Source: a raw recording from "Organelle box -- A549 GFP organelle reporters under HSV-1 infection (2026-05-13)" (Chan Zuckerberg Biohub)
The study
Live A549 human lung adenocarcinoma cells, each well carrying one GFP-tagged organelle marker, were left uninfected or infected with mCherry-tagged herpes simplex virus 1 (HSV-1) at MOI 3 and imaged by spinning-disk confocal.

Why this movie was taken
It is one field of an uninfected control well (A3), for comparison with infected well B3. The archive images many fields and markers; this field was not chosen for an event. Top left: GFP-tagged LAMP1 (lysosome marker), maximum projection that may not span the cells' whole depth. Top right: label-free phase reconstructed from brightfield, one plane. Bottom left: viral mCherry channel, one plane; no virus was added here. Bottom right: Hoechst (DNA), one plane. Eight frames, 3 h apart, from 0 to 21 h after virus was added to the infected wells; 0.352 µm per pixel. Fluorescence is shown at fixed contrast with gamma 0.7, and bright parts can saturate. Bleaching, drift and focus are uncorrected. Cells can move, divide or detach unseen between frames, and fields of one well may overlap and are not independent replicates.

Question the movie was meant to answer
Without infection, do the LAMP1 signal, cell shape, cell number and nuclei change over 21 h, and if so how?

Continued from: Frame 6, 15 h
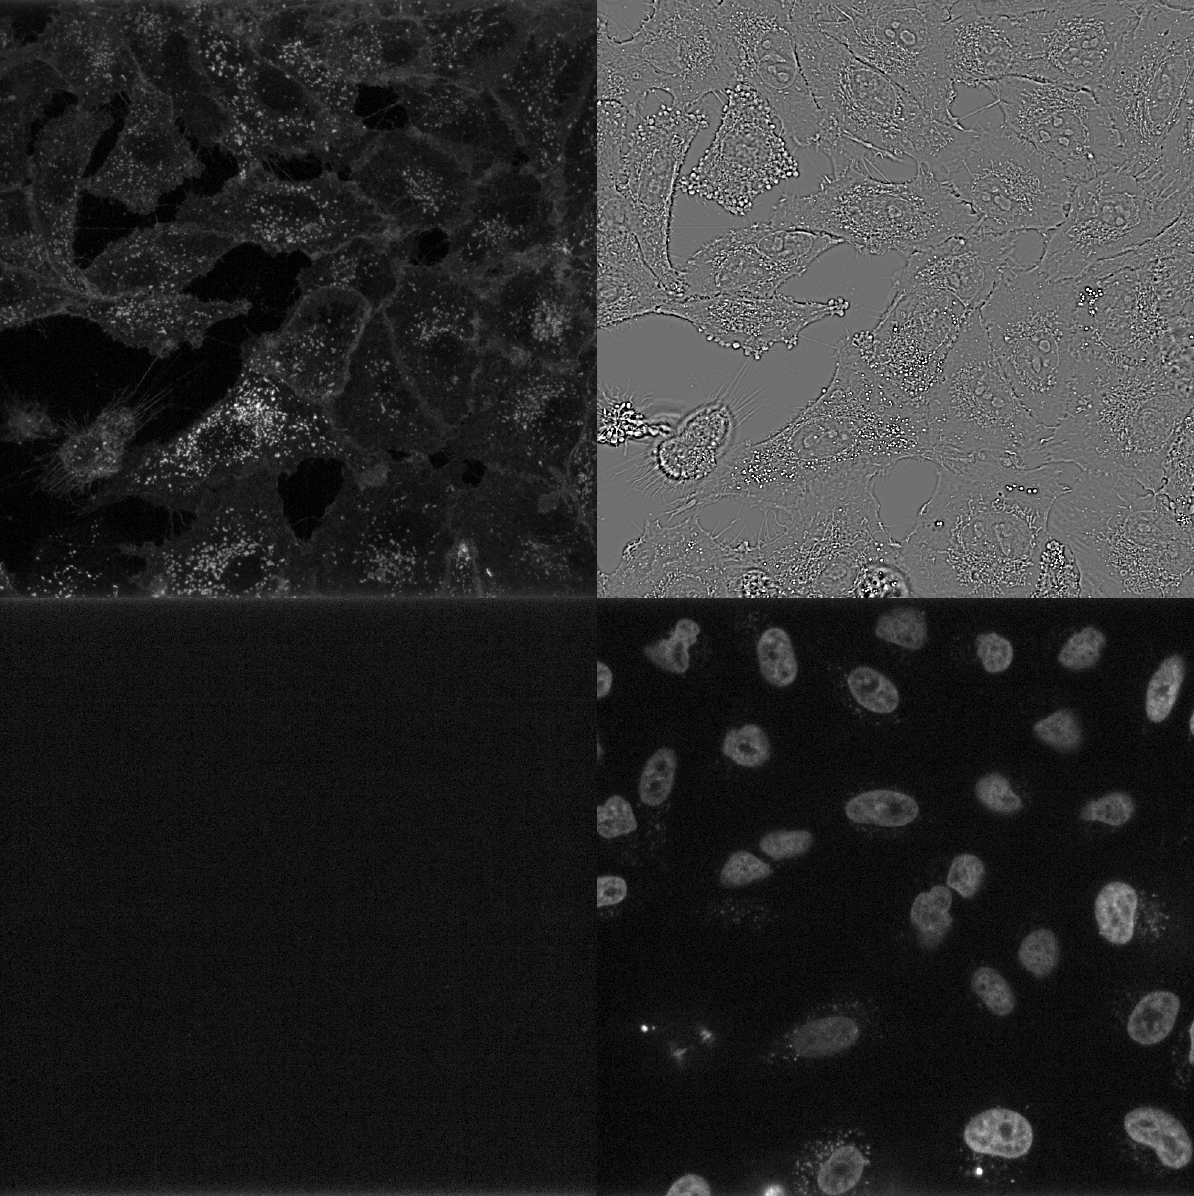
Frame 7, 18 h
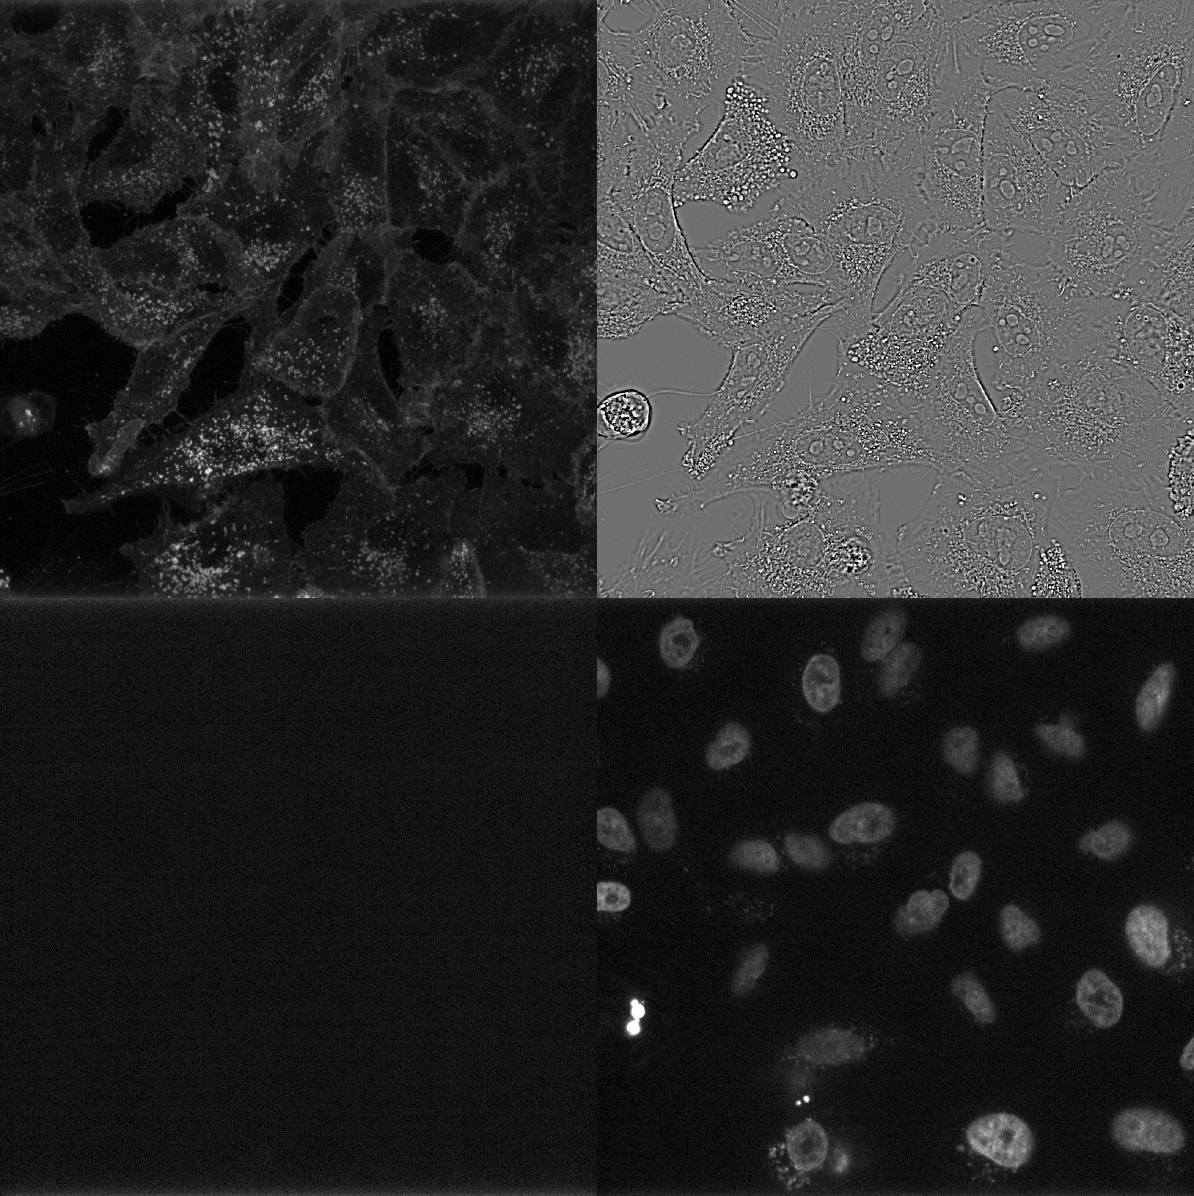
The burst of division has ended and the cells are re-spreading, while one cell in the large left gap has probably died. A rounded body now holds a few small, saturated DNA balls, with LAMP1 drawn into a compact core. Smooth, separate beads fit apoptotic chromatin collapse better than a metaphase plate and strengthen the death reading for the shrunken body seen nearby at 15 h, although it could instead be a failed daughter of the two-lobed cell.

That two-lobed cell is gone. A spindle-shaped cell with one small, elongated nucleus now reaches from near its old site to the sheet, probably a re-spread daughter; its sister's fate is unclear. Elsewhere nuclei look interphase and their number is similar, so little net growth is visible.

Granular bodies with DNA beads or blurred Hoechst persist on or inside cells near the lower edge, compatible with debris being cleared by neighbours. In the living cells LAMP1 stays punctate, and mCherry remains absent: without virus, this field still shows isolated death and constant remodelling.

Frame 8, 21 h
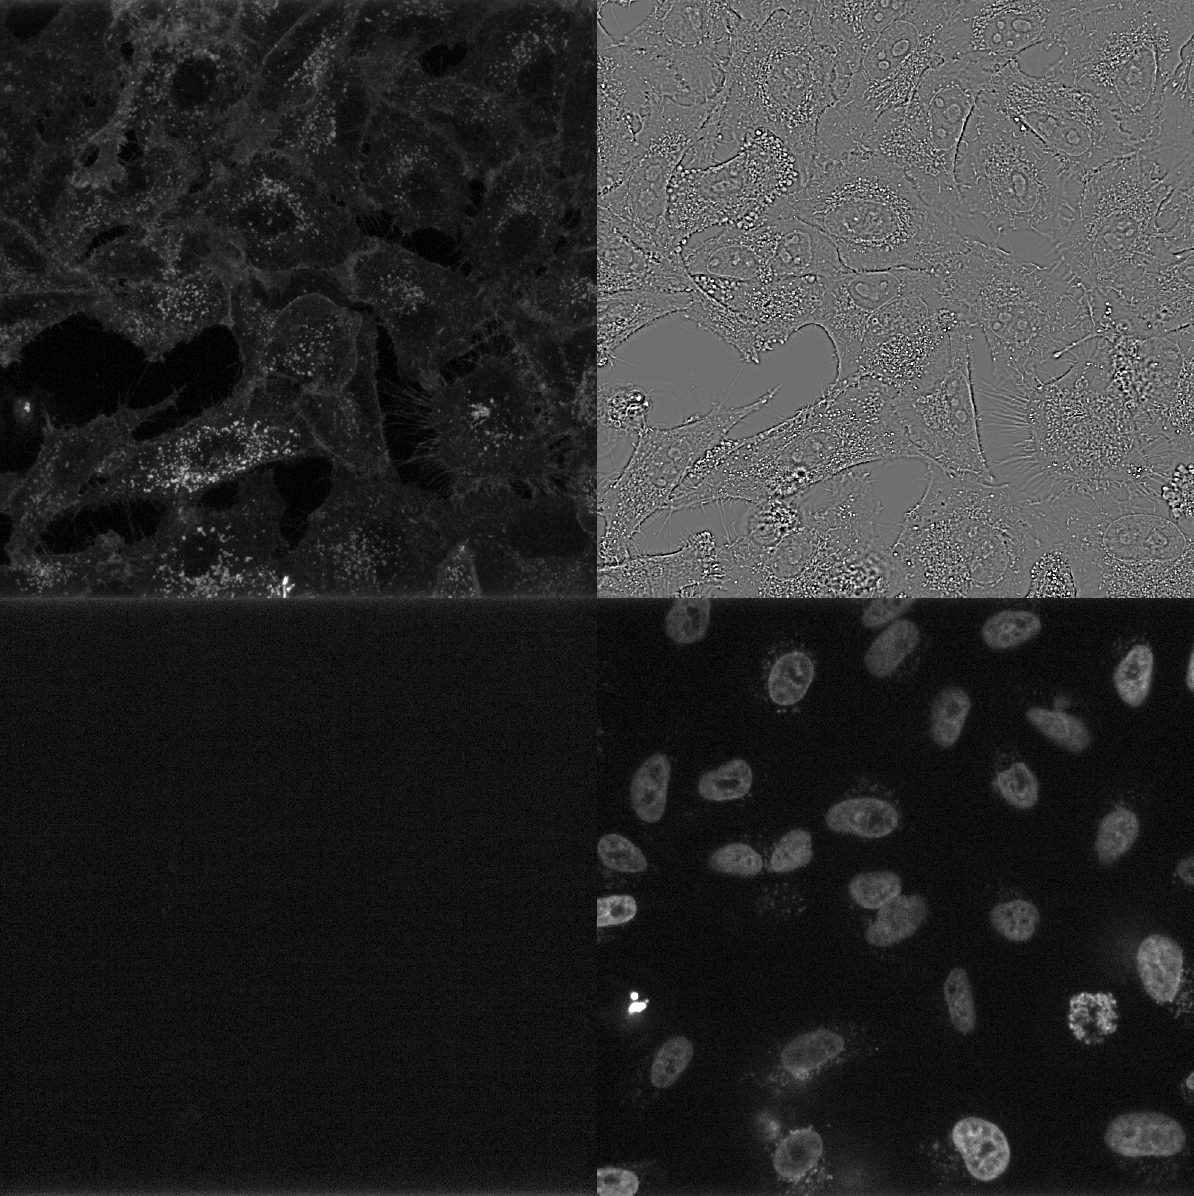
One cell on the right has entered mitosis, showing that division continues after the 12 h burst. Its nucleus was a large interphase oval at 18 h; now its chromatin is condensed into a thread-like rosette with no visible nucleoli, fitting late prophase or prometaphase. The cell margin is retracting, leaving radial fibres. Many of its LAMP1 puncta have drawn from a loose juxtanuclear cloud into a tight cluster over one side of the chromosomes, while others stay scattered; minus-end transport toward a centrosome is a probable cause.

The probable daughter in the left gap has let go of the cells above it and moved about 43 µm, respreading along the bright fine-puncta LAMP1 cell; its nucleus has enlarged. Its move shifts the open space rather than enlarging it, and the bare area around it is somewhat smaller than at 18 h. The rounded body beside it keeps saturated DNA beads but is more shrunken and irregular and has lost much of its surface LAMP1, which strengthens the death reading. A coarse LAMP1 cluster near debris at the lower edge could be lysosomes processing engulfed material.

Nuclear number is similar to 18 h, mCherry remains absent, and LAMP1 stays punctate without field-wide redistribution. The uninfected baseline is therefore motile and locally variable, not static.

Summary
Uninfected A549 cells couple adhesion, crawling and division. Spread cells hold substrate and neighbours, detach and round for mitosis on retraction fibres, then respread. From 0 to 9 h, cells crawled and flattened until bare substrate fell from about a quarter or a third of the field to about a tenth, even as single contacts broke. At 12 h four cells were in mitosis: one in metaphase, two in late anaphase or telophase and one cut by the field edge, and their rounding briefly opened gaps. By 15 h those cells had been replaced by small interphase nuclei, probably their daughters, while a probable new division appeared in the left gap. A shrunken body there at 15 h and saturated, rounded DNA beads at 18 to 21 h suggest isolated apoptosis. Another cell was in late prophase or prometaphase at 21 h.

LAMP1-GFP marked lysosomal puncta throughout, scattered or juxtanuclear, plus faint surface membrane. These patterns shifted within individual cells, probably through microtubule transport, fusion and fission, without a shared direction. The viral mCherry channel stayed empty.

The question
The movie answers it partly. LAMP1 stays punctate at every time, and its mild enrichment near nuclei shows no sustained field-wide trend. The brightest puncta lose half or more of their contrast over 21 h, but they dim similarly in other uninfected fields and in an infected one; bleaching could explain this, so it is not evidence of less LAMP1. Shape changes continually through migration and mitosis (6, 12, 15 and 21 h), and the field becomes more confluent. Nuclear profiles rise from about 23 at 0 h to about 31 at 15 to 21 h, counting edge nuclei; three other fields of the same well also fill in and gain nuclei. Division contributes (12 to 15 h), but entry and exit prevent a growth rate. Most nuclei stay oval with nucleoli; exceptions are mitotic, lobed or apparently dying. Fields of one well with 3 h gaps are not independent replicates, and infected well B3 is not shown in this movie.

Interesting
1. At 21 h, a tight LAMP1 cluster overlies one side of the condensed chromatin rosette, whereas dividing cells at 12 h keep several separate puncta. Lysosomes may gather near centrosomes early in mitosis, then disperse for inheritance. Confidence is low to moderate, from one cell. Minute-scale imaging with a centrosome marker and dynein inhibition would test it.

2. Cytoplasmic Hoechst specks recur beside nuclei, and at every time about three quarters or more of them sit on LAMP1 puncta, far above chance. They are probably dye trapped in lysosomes, as weak bases often are [PMC11623935], although engulfed DNA in lysosomes is also possible; mitochondrial DNA is less likely. Confidence is moderate to high for the location, moderate for the cause. Bafilomycin and an undyed control would test trapping. It matters because such specks could be mistaken for viral DNA in infected wells.

3. At 12 h, one metaphase cell has chromatin off its plate, free of LAMP1, and lobed nuclei recur. Faint strands in one anaphase are weaker evidence, because lysosomes crowd the same midzone. Chromosome missegregation could be intrinsic to this line or promoted by Hoechst and illumination. Confidence is low. Frequent z-stacks with and without dye, and kinetochore or γH2AX staining, would test this.

